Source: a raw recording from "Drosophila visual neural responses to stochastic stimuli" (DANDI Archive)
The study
The authors alter ion channel expression in single neuron types of the fly's motion-detection circuit, and ask how the timing of each input affects the speed tuning of the direction-selective T4 (light edges) and T5 (dark edges) cells. Flies view visual stimuli during two-photon imaging.

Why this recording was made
It is one of many, covering manipulated flies and genetic controls. This female carries RNAi against the potassium channel slowpoke in Mi1, an excitatory input to T4. The calcium sensor GCaMP6f (brighter when calcium rises) is in T4 and T5. Left panel: fluorescence, fixed contrast. Right panel: dF/F against each pixel's 25th percentile in this clip, from -44.7% (black) to +251.1% (white), dim pixels damped. The clip is the first 59.69 s (raw frames 1-780 of 12762), 4 raw frames averaged per frame, about 0.31 s apart, taking the stated 13 Hz as correct (the series header says 3 Hz). Smoothed by 1 px; no bleaching correction. Stored frames appear already motion-corrected, so black margins or jumps may occur. Horizontal stripes or uniform flicker are probably stray stimulus light. Scale, orientation and stimulus times are not recorded. The clip was not chosen for its content and may be uneventful.
Question for the movie: does T4/T5 fluorescence change during this minute, and if so, where and when?

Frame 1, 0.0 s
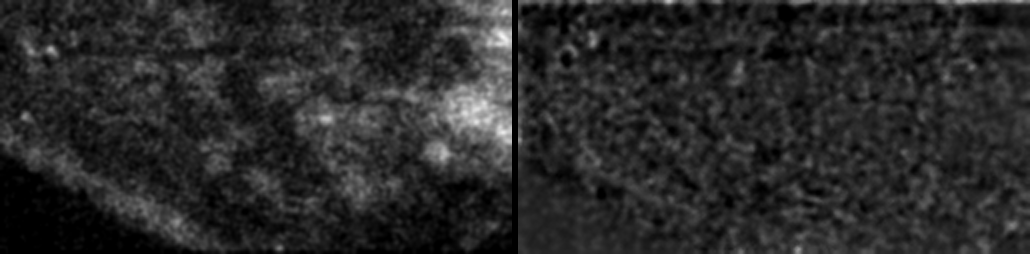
T4 and T5 are the first direction-selective neurons in the fly's ON and OFF motion pathways. From other work, T4 dendrites in the innermost medulla layer compare excitation from Mi1 and Tm3 with inhibition from Mi9, Mi4, C3 and CT1 at neighbouring points in visual space. T5 does the equivalent in the lobula with different inputs, and both send axons to four lobula plate layers, one per preferred direction. Slowpoke is a calcium-activated potassium channel that helps repolarize membranes, so knocking it down in Mi1 probably alters the timing of T4's excitation, and with it T4's speed tuning. T5 lacks direct Mi1 input, making it a useful internal comparison.

T4/T5 appear to be at or near resting calcium now: dF/F is close to zero across the tissue, with only fine noise and no cluster of active terminals or dendrites. GCaMP6f is brightest in dense tissue at one side, probably neuropil packed with T4/T5 processes, and fainter patches may be sparser processes or cell bodies. That brightness reflects sensor amount and process density as well as calcium, so it does not by itself mean activity. Small paired dark-and-light marks at isolated bright spots fit a slight tissue shift better than firing.

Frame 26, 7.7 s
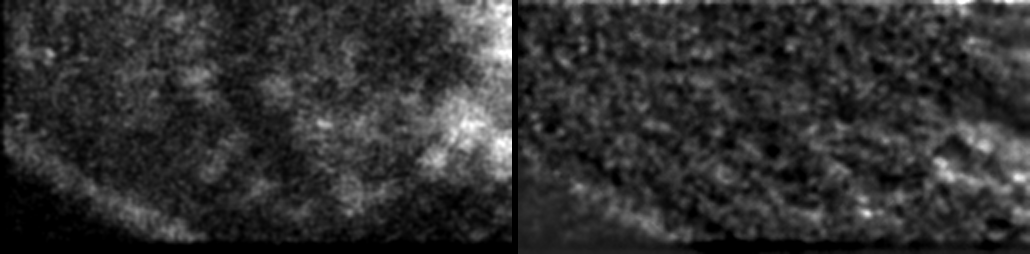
T4/T5 show no clear stimulus-like calcium response yet; the strongest change, at 7.7 s, is better explained by the brain moving. Light and dark dF/F patches appear side by side in the dense neuropil just as the neighbouring round profile, possibly a cell body, loses its shape. The outer tissue rim brightens too and fine structure blurs, whereas real firing should raise signal in particular T4/T5 processes without displacing the tissue. The fly may have flexed a muscle or shifted its head, perhaps partly carrying tissue out of the focal plane. A weaker jolt at 0.3 to 0.6 s also mixes gains with losses.

Between the two, one compact spot in the mid-tissue brightens from about 2.8 s, stays brightest from about 4.3 to 6.8 s and drops at 7.7 s. The tissue between it and the dense neuropil rises with it, by about a quarter from 4.9 to 7.1 s, and the neuropil gains faintly. This joint, slow rise could be calcium building in connected processes, but small spots near the opposite side also sharpen, so focal drift is at least as likely. It cannot be assigned to T4 or T5, or to the Mi1 knockdown.

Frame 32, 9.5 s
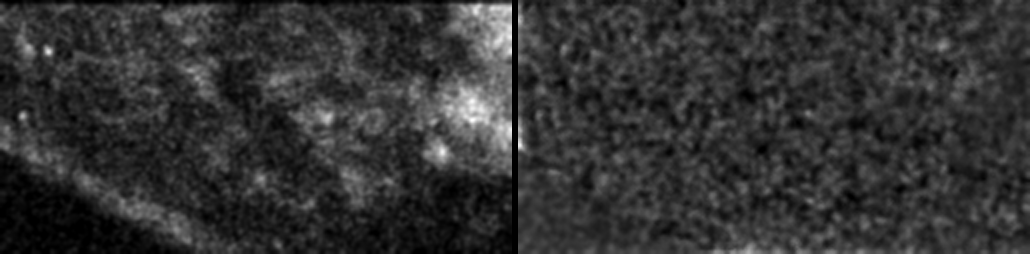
T4 and T5 return to, or simply remain at, baseline calcium, and the disturbance at 7.7 s now looks even more like a brief brain movement. The paired light and dark dF/F patches in the dense neuropil are mostly gone by 8.0 s, leaving a weak, diffuse brightening that fades by about 8.3 s, while the neighbouring round profile, possibly a cell body, regains its compact shape. GCaMP6f can also fall within a few hundred milliseconds, so speed alone does not rule out a calcium signal. Tissue shape and fluorescence recovering together fit the tissue slipping back into place and focus better, although a small calcium component cannot be excluded.

From then to 9.5 s, no group of T4/T5 processes rises above the noise. However, an even glow begins to build from about 8.3 s, and it also fills the area without tissue. That is not calcium; it is probably light from the fly's screen, which would mean that the scene is brightening, perhaps as a light edge enters. Wavy, streaky texture at 9.2 s suggests another slight movement. T4/T5 watching the part of the scene not yet crossed should still be quiet.

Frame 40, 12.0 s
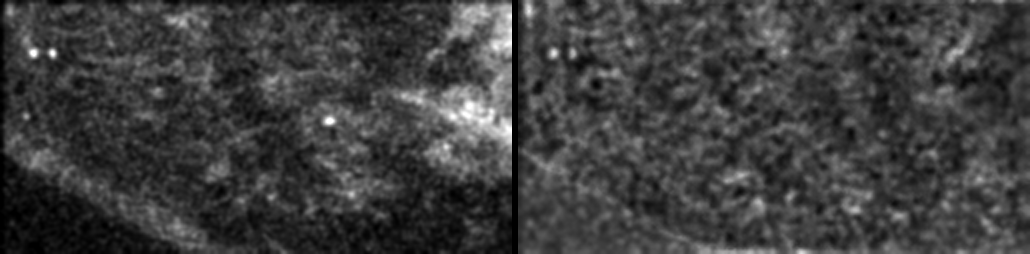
Small groups of T4/T5 processes probably raise their calcium in sequence here, before the brain moves again. Two spots brighten near the lower tissue edge at 10.2 s; at 10.5 and 10.8 s the gain lies in neighbouring processes farther along, and at 11.1 to 11.7 s farther still, on a band that runs away from that edge, alongside the outer rim. Each patch gains about 50 to 130% above the background and lasts roughly 0.3 to 0.6 s, while the dense neuropil and round profile keep their places. Movement or focus would not easily carry a gain steadily along one band.

Meanwhile the even glow keeps growing, even where there is no tissue, so a light edge is probably crossing the screen. T4/T5 terminals keep a map of visual space in each lobula plate layer (PMC5047565), so such an edge would activate neighbours in turn. Two other flies in this dataset show stronger waves advancing the same way at about 11 to 13 s. T4 would be the expected responder to a light edge, although both cell types carry the sensor.

At 12.0 s the brain clearly shifts: the dense neuropil becomes a slanted band and the round profile loses its compact form.

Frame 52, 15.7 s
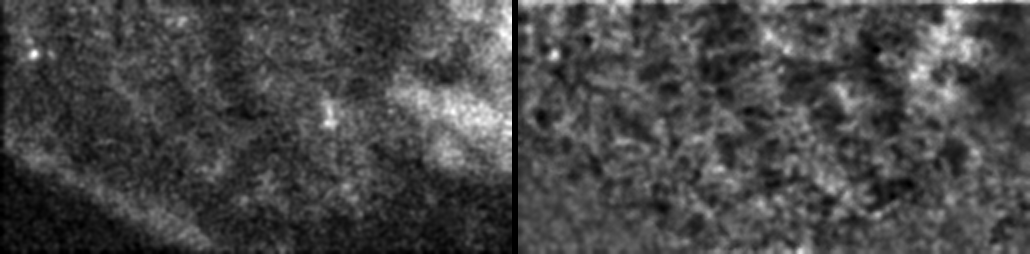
T4/T5 fall quiet between brain movements, and a new displacement at 15.7 s is the main event. The shift begun at 12.0 s is strongest at 12.3 s and is settling by 12.6 s. From 13.2 to 14.5 s the dense neuropil and round profile hold compact shapes and no group of T4/T5 processes rises locally. The dF/F level is nevertheless about 30% above its start across the tissue, because the even glow has reached a plateau that also fills the tissue-free area; this is probably a steadily bright screen, not calcium. Silence under steady light is what motion detectors should show once an edge has passed.

Fine structure softens at 15.1 s and the neuropil begins to slant at 15.4 s. At 15.7 s it is a slanted band again, much as at 12.3 s. Its edge gains dF/F, but a dark dF/F spot is left where the round profile usually sits, and that profile blurs and dims. Gain beside loss fits structures moving into and out of each pixel, probably with a focus change. The similar arrangement suggests the brain is pushed repeatedly in a similar way, perhaps by muscle contraction. A calcium rise in the neuropil could be hidden within this, but cannot be separated here.

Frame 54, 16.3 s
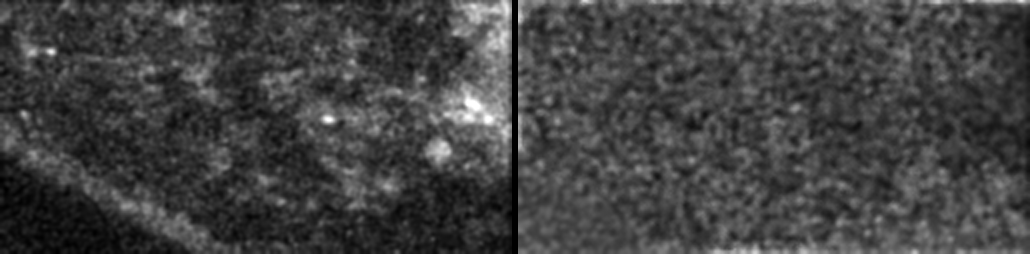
T4/T5 are back at resting calcium as the brain settles from the 15.7 s displacement, so that event still reads as movement rather than firing. The return takes about 0.6 s. By 16.0 s the dense neuropil has lost its slanted band shape and the round profile has re-formed, though both are still soft. By 16.3 s both are compact again and fine processes are sharp across the tissue. The bright spot in the mid-tissue, stretched at 15.7 s, also shrinks back to a point, so the distortion extended well beyond the neuropil.

The dF/F gain at the neuropil edge collapses to a few small spots by 16.0 s and is gone by 16.3 s, with no group of processes left active. GCaMP6f can decay this fast, so a brief calcium rise remains possible, but the signal disappears along with the distortion. This recovery resembles those after 7.7 and 12.0 s, suggesting tissue that springs back after each push, probably from muscle contraction.

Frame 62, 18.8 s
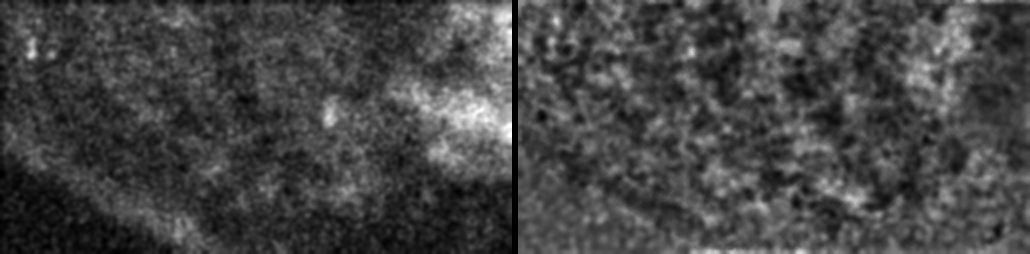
T4/T5 show no separable calcium response; the brain is displaced again at 18.8 s, the fourth clear disturbance after 7.7, 12.0 and 15.7 s. Until 18.5 s the dense neuropil and round profile largely keep their arrangement, and dF/F stays evenly raised by the steady background glow with no local group of processes standing out. Fine processes soften at 17.2 and 17.8 s but sharpen at 17.5 and 18.5 s, so the tissue is probably making small movements in and out of focus.

Within one frame the neuropil then spreads into a broad slanted mass, the round profile loses its compact outline, and the mid-tissue bright spot stretches. Gains and losses of dF/F are mixed across the tissue, with a dark strip along the outer rim. The strongest gain borders the dense neuropil, where bright processes could have slid into dimmer pixels, though a local calcium rise could be hidden there. Recurrence every few seconds fits repeated muscle contractions, but the muscle is not visible. Because this push comes while the glow is steady, an edge moving across the screen is an unlikely trigger.

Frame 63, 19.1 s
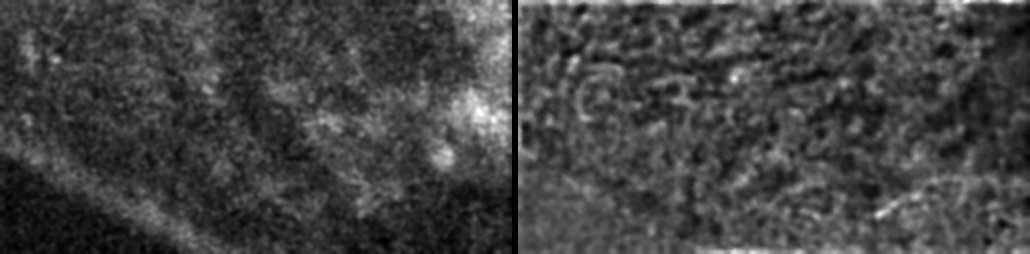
T4/T5 are back near resting calcium as the brain springs back from the 18.8 s displacement, so the dF/F gain beside the dense neuropil still reads mainly as movement. Within one frame, about 0.3 s, the neuropil shrinks from a broad slanted mass and the adjacent round profile, possibly a cell body, becomes compact again, while the dF/F gain breaks up into noise-level speckle. GCaMP6f could fall substantially in that time, so a small calcium component remains possible.

Recovery looks incomplete. The mid-tissue bright spot has not re-formed as a point, and faint patches of neuropil between it and the round profile suggest that the tissue is still slightly shifted or at another depth. Fine curved dF/F streaks, including a thin arc below the neuropil, match no process in the fluorescence and are probably residual motion or registration distortion, not active T4/T5 axons or dendrites.

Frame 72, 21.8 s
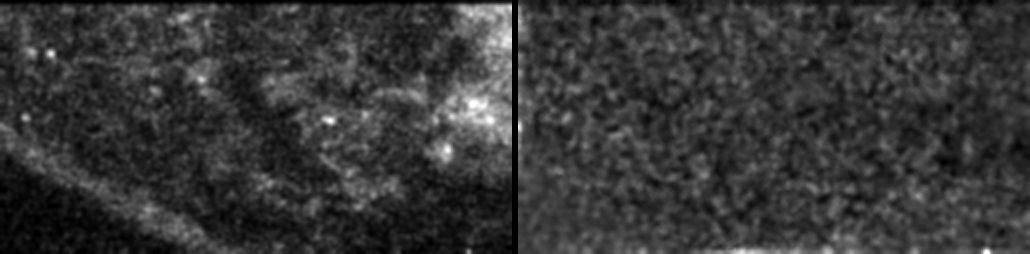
T4/T5 show no local calcium rise for about two seconds as the brain finishes settling from the 18.8 s push. By 19.7 s the curved dF/F streaks have vanished and the neuropil and round profile are compact, which supports reading those streaks as residual distortion rather than active axons or dendrites. From then to 21.8 s dF/F shows only fine, changing speckle, with no group of processes rising together across successive frames. Even the dense neuropil, where brighter signal makes the relative noise lower, shows no clear rise.

Fine processes soften at 21.5 s and sharpen again at 21.8 s, when the mid-tissue spot is once more a distinct point. With no matching dF/F gain there, this fits structures returning to their usual position and focus, not firing.

From about 20 s the even glow starts to fall in tissue and in the tissue-free area alike. The screen is probably darkening, perhaps as a dark edge enters, so this decline is not a loss of T4/T5 calcium. A dark edge should drive T5 rather than T4, but neither has visibly answered by 21.8 s; the edge may not yet have reached the part of the scene these processes see.

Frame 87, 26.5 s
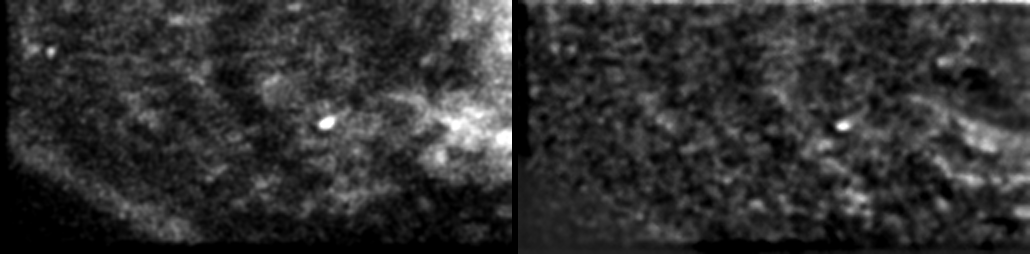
T4/T5 show no clear response to the darkening scene before the brain is displaced again at 26.5 s, the fifth clear push. The even glow fades until about 25 s, probably as a dark edge crosses the screen. In two other flies with the same RNAi, waves of calcium cross the tissue at about 23 to 24.5 s. Here only faint gains near the lower tissue edge at 22.2 to 22.8 s could correspond, and they do not continue along a path.

Instead, fluorescence climbs slowly in the mid-tissue. The tissue between the familiar spot and the dense neuropil gains about a third from 23 to 26 s, much like the slow rise at 4.9 to 7.1 s, and again while the screen is probably dark. Sustained calcium in darkness is possible, as is slow drift in depth. A small movement at 24.0 s, which briefly slants the neuropil, is superimposed on it.

At 26.5 s the neuropil becomes a slanted band and the round profile merges into it. Two strips of dF/F gain flank a darker gap near that profile's usual position, as expected when bright tissue slides across pixels. The registration margin also switches sides, supporting a real in-plane shift. The irregular spacing of these pushes suggests sporadic muscle contractions rather than a steady rhythm.

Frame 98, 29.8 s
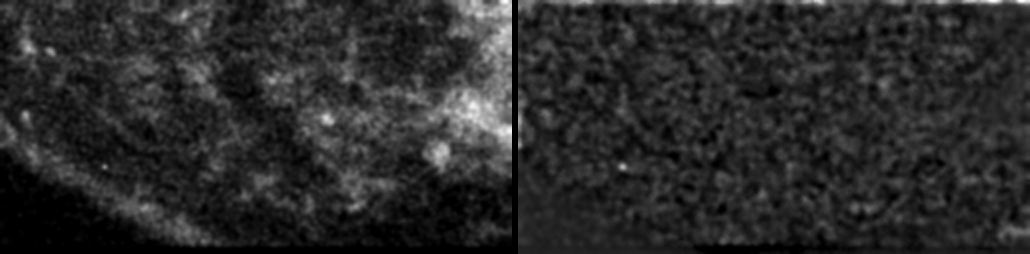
T4/T5 fluorescence stays raised in the mid-tissue and dense neuropil for about two seconds after the 26.5 s push, and a sixth clear brain displacement follows at 29.2 s. The lingering gain is not just slow recovery, because the mid-tissue rise began about 3 s before the push. One patch of neuropil is still raised at 27.1 and 27.7 s and fades by 28.6 s, and the tissue between it and the mid-tissue spot drops at about 28.3 s, although the spot itself remains bright. Sustained calcium in a few processes could do this while the screen is dark. However, the round profile remains partly merged with the neuropil, so the tissue is probably also shifted or at another depth.

At 29.2 s the neuropil spreads toward the mid-tissue, with dF/F gained on that side and lost behind it, while the mid-tissue spot stretches. This is the largest distortion so far. Its gain pattern differs from the slanted strips at 26.5 s, so the brain probably does not move the same way each time. By 29.8 s the round profile is compact and the gain has vanished, favouring movement over firing for that event.

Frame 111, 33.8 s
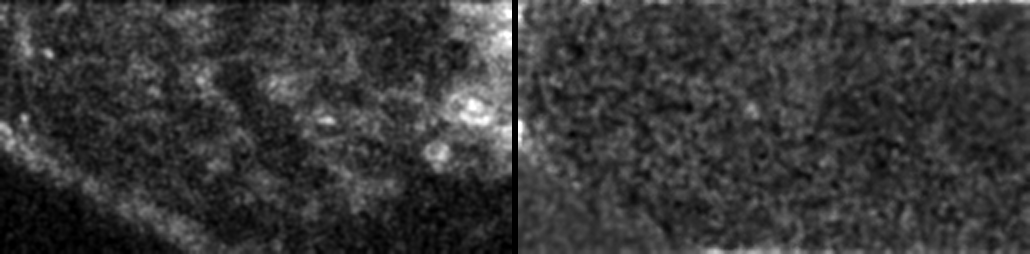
T4/T5 may begin to respond to a brightening scene late in this interval, after the brain rests through 31.1 s and is pushed a seventh time at 32.0 s. In that push the dense neuropil spreads and softens, the round profile blurs into it, and dF/F rises in patches on the neuropil's mid-tissue side, with losses between them. By 32.6 s the round profile is compact again, so the gains at 32.0 s read mainly as movement.

From 32 s the even glow returns in tissue and in the tissue-free area, so a light edge is probably crossing the screen again. As it does, one end of the outer rim gains steadily from 32.6 s to roughly half above its usual level by 33.8 s, while the tissue holds its place. A spot near the lower tissue edge also doubles for about a frame at 32.9 s. The rim may carry labelled axons or dendrites, so calcium is possible in both, but the spot follows the push closely and could be a change in depth.

The round profile now has a brighter rim around a dimmer centre. That ring fits a cell body, since GCaMP6f is largely kept out of the nucleus, and modestly strengthens the earlier guess. With no matching dF/F gain, its sharper look probably reflects focus, not calcium.

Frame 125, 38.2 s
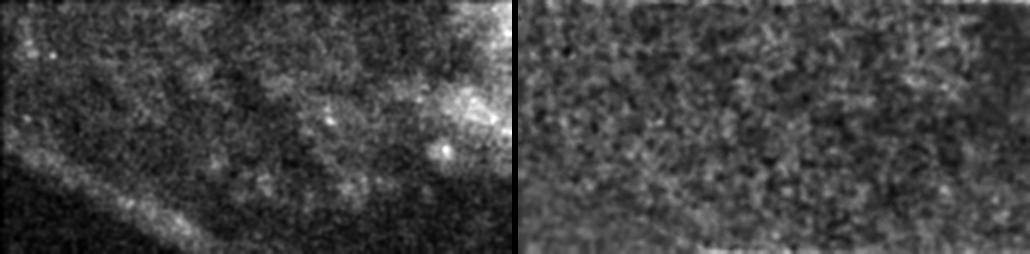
T4/T5 processes probably raise their calcium in sequence at 34.2 to 35.4 s, as the scene brightens. A patch in the mid-tissue gains about 60 to 80% at 34.2 and 34.5 s. The gain then reaches the lower tissue edge, where a compact spot with fainter neighbours more than doubles at 35.1 s, roughly triples at 35.4 s and is gone by 36.0 s, plausible for a short GCaMP6f transient. The advance runs toward the lower edge, opposite to that at 10.2 to 11.7 s, and uses a neighbouring band farther from the outer rim. Other flies in this dataset also show waves toward that edge at this time.

This is what direction-selective terminals should do: in other work, T4/T5 of opposite preferred directions end in different lobula plate layers (PMC6361130). The glow is rising, so a light edge, and therefore T4, is the likelier cause. Tissue blurs slightly at 35.1 s and a ring-like profile appears beside the neuropil at 35.4 s, so a small depth change may add to the last spot, but would not explain the earlier patch. The rim end stays raised until about 36 s.

By 38.2 s local gains have ended; dF/F is raised evenly by the glow. The round profile has a bright centre again, which weakens the nuclear-exclusion argument for a cell body.

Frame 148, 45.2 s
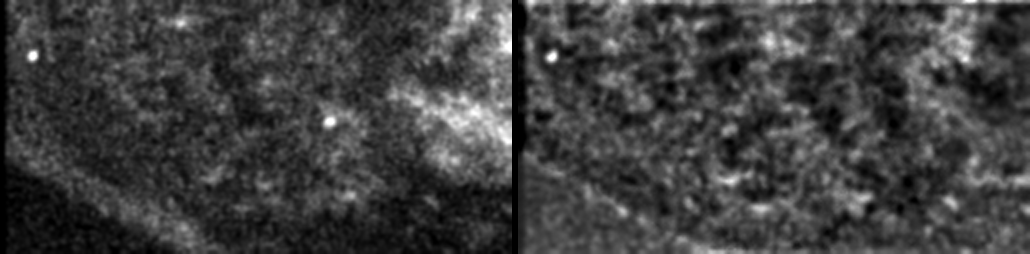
T4/T5 show no separable calcium response while the screen is probably steadily bright, and the brain is pushed twice, at 38.8 and 45.2 s, with a smaller shift at 41.8 s. The eighth clear push starts at 38.5 s, when the dense neuropil slants; at 38.8 s it spreads, the round profile merges with it and dF/F gains and losses mix across the tissue, but by 39.1 s both are compact again. At 41.8 s the neuropil slants and the round profile fades while a ring of dF/F gain appears beside the neuropil. Its dim centre suggests the cytoplasm of one or more cell bodies around unlabelled nuclei, probably brought into focus rather than activated. Streaky texture at 42.8 s fits further movement, and by 44.0 s the round profile is compact.

The ninth push builds from 44.6 s, as the even glow is starting to fall. At 45.2 s the neuropil forms a slanted band and absorbs the round profile, with gains and losses mixed across the tissue. A compact point brightens strongly at the opposite side as the mid-tissue spot sharpens, which favours a depth change over local firing. Local calcium has otherwise been quiet since the sweep at 34 to 35 s, as expected of motion detectors under steady light.

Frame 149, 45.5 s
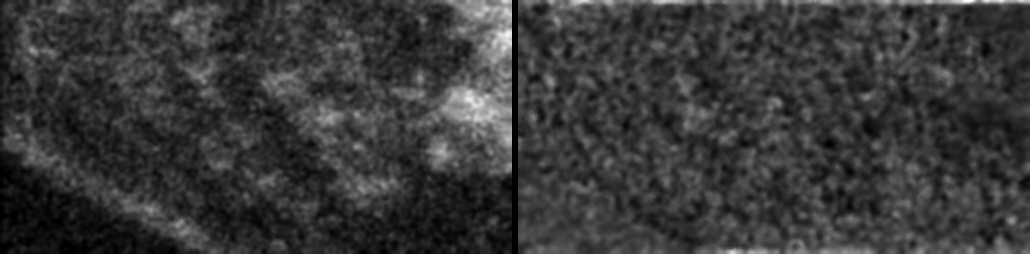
T4/T5 are back near resting calcium as the brain springs back from the 45.2 s push within one frame, about 0.3 s, matching the fastest earlier recoveries. The slanted band splits again into compact dense neuropil with the round profile beside it, and the branching dF/F gain along the neuropil's mid-tissue side breaks up into speckle, leaving only a small, weak patch. GCaMP6f could lose much of its signal in that time, so a minor calcium component remains possible.

The two brightest points, in the mid-tissue and at the opposite side, vanish together as the tissue changes shape. This supports small bright structures passing out of the focal plane rather than two distant processes ending a calcium transient at once. Diffuse patches of neuropil now stand out across the mid-tissue without a clear matching dF/F gain, so they probably show resting sensor in processes back in view, not newly active T4/T5. The missing mid-tissue point suggests that the depth may still differ slightly from earlier rest periods.

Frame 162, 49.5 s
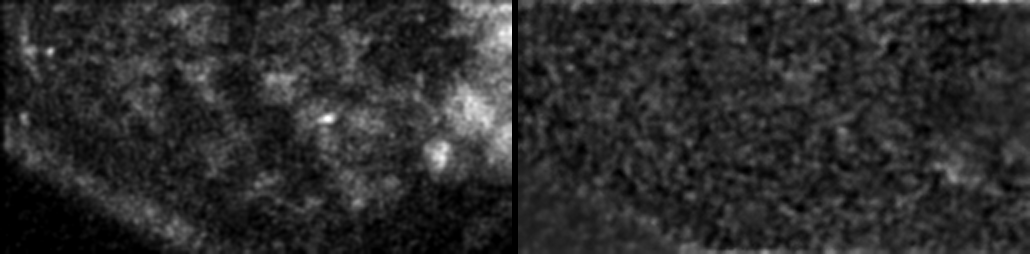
T4/T5 processes probably raise their calcium in sequence at 46.8 to 48.0 s, as the scene darkens. A patch in the mid-tissue gains about 60 to 90% at 46.8 and 47.1 s; the gain then moves toward the lower tissue edge, where a compact spot more than doubles at 47.4 s and a weaker gain lingers to 48.0 s. A thin oblique process between the outer rim and the mid-tissue brightens at 47.1 s, possibly an axon. The neuropil and round profile hold their places. The even glow is falling, so a dark edge is the likely cause and T5 the expected responder. The advance has the same direction as the one at 34.2 to 35.4 s, as expected if T4 and T5 sharing a preferred direction end in the same layer. Two other flies with the same RNAi show waves toward this edge at the same time.

A small bright structure crossing the focal plane could add to the 47.4 s spot, because the mid-tissue point is missing then and re-forms only by 48.9 to 49.5 s. But drift would not easily produce an ordered path.

At 49.5 s the round profile brightens and sharpens with a weak dF/F gain, probably from refocusing, although a small calcium rise is possible.

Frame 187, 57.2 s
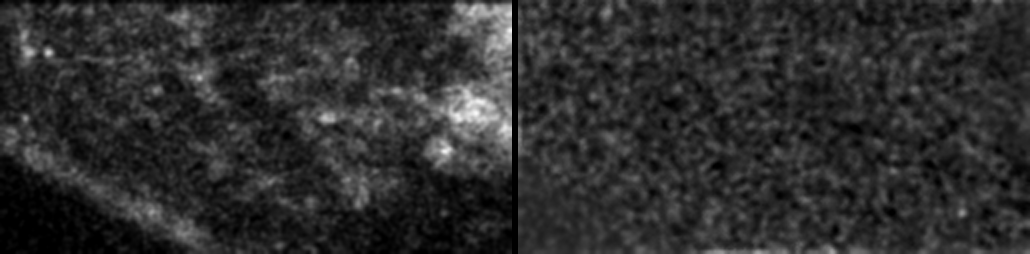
T4/T5 fluorescence rises slowly in the mid-tissue from about 50 to 56 s, while the glow is at its minimum and the screen probably dark. The mid-tissue point is near its brightest from 51.7 to 55.7 s, the tissue between it and the dense neuropil gains about a third by 55 s, and the neuropil gains weakly. At 54.8 s the point briefly becomes two, inside a wider cluster of dF/F gain with no clear dark partner. All this has largely faded by 56.3 s, and by 57.2 s the point is dim.

This is the third such rise, after those at about 5 to 7 and 23 to 28 s, and each comes while the screen is dark. One possibility is sustained calcium in particular T4/T5 processes during darkness. A depth change that recurs with the stimulus could also do it, since this is always the same bright structure and its surroundings, so the cause stays open.

Two small movements interrupt it. At 49.8 s a partial ring of dF/F gain surrounds the round profile, which stays bright until about 50.8 s, and at 51.7 s the neuropil gains at its edge as the round profile softens. Neither reading bears on the Mi1 knockdown.

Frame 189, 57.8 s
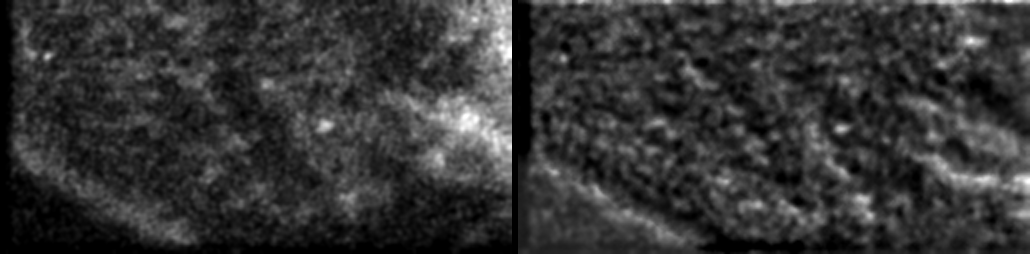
T4/T5 show no separable calcium response; the brain is pushed a tenth clear time at 57.8 s, just as the even glow has started to rise again. At 57.5 s the dense neuropil and round profile still hold their places, with only a faint dF/F gain at the profile's edge, so most of the displacement develops within one frame. The neuropil then slants, the round profile blurs, and two strips of dF/F gain flank a dark crescent near that profile's usual position, much as at 26.5 s. Some pushes therefore probably share a direction, even if others differ.

The outer rim gains dF/F on its outer side and loses it just inside, as expected for labelled tissue sliding outward. The neuropil's strongest gain also lies along its outer border, so one tissue-wide shift, probably from muscle contraction, explains both better than simultaneous firing. The mid-tissue point does not brighten beyond its level at 57.5 s, so this push does not reproduce the 50 to 56 s rise. A small calcium rise could still be hidden here.

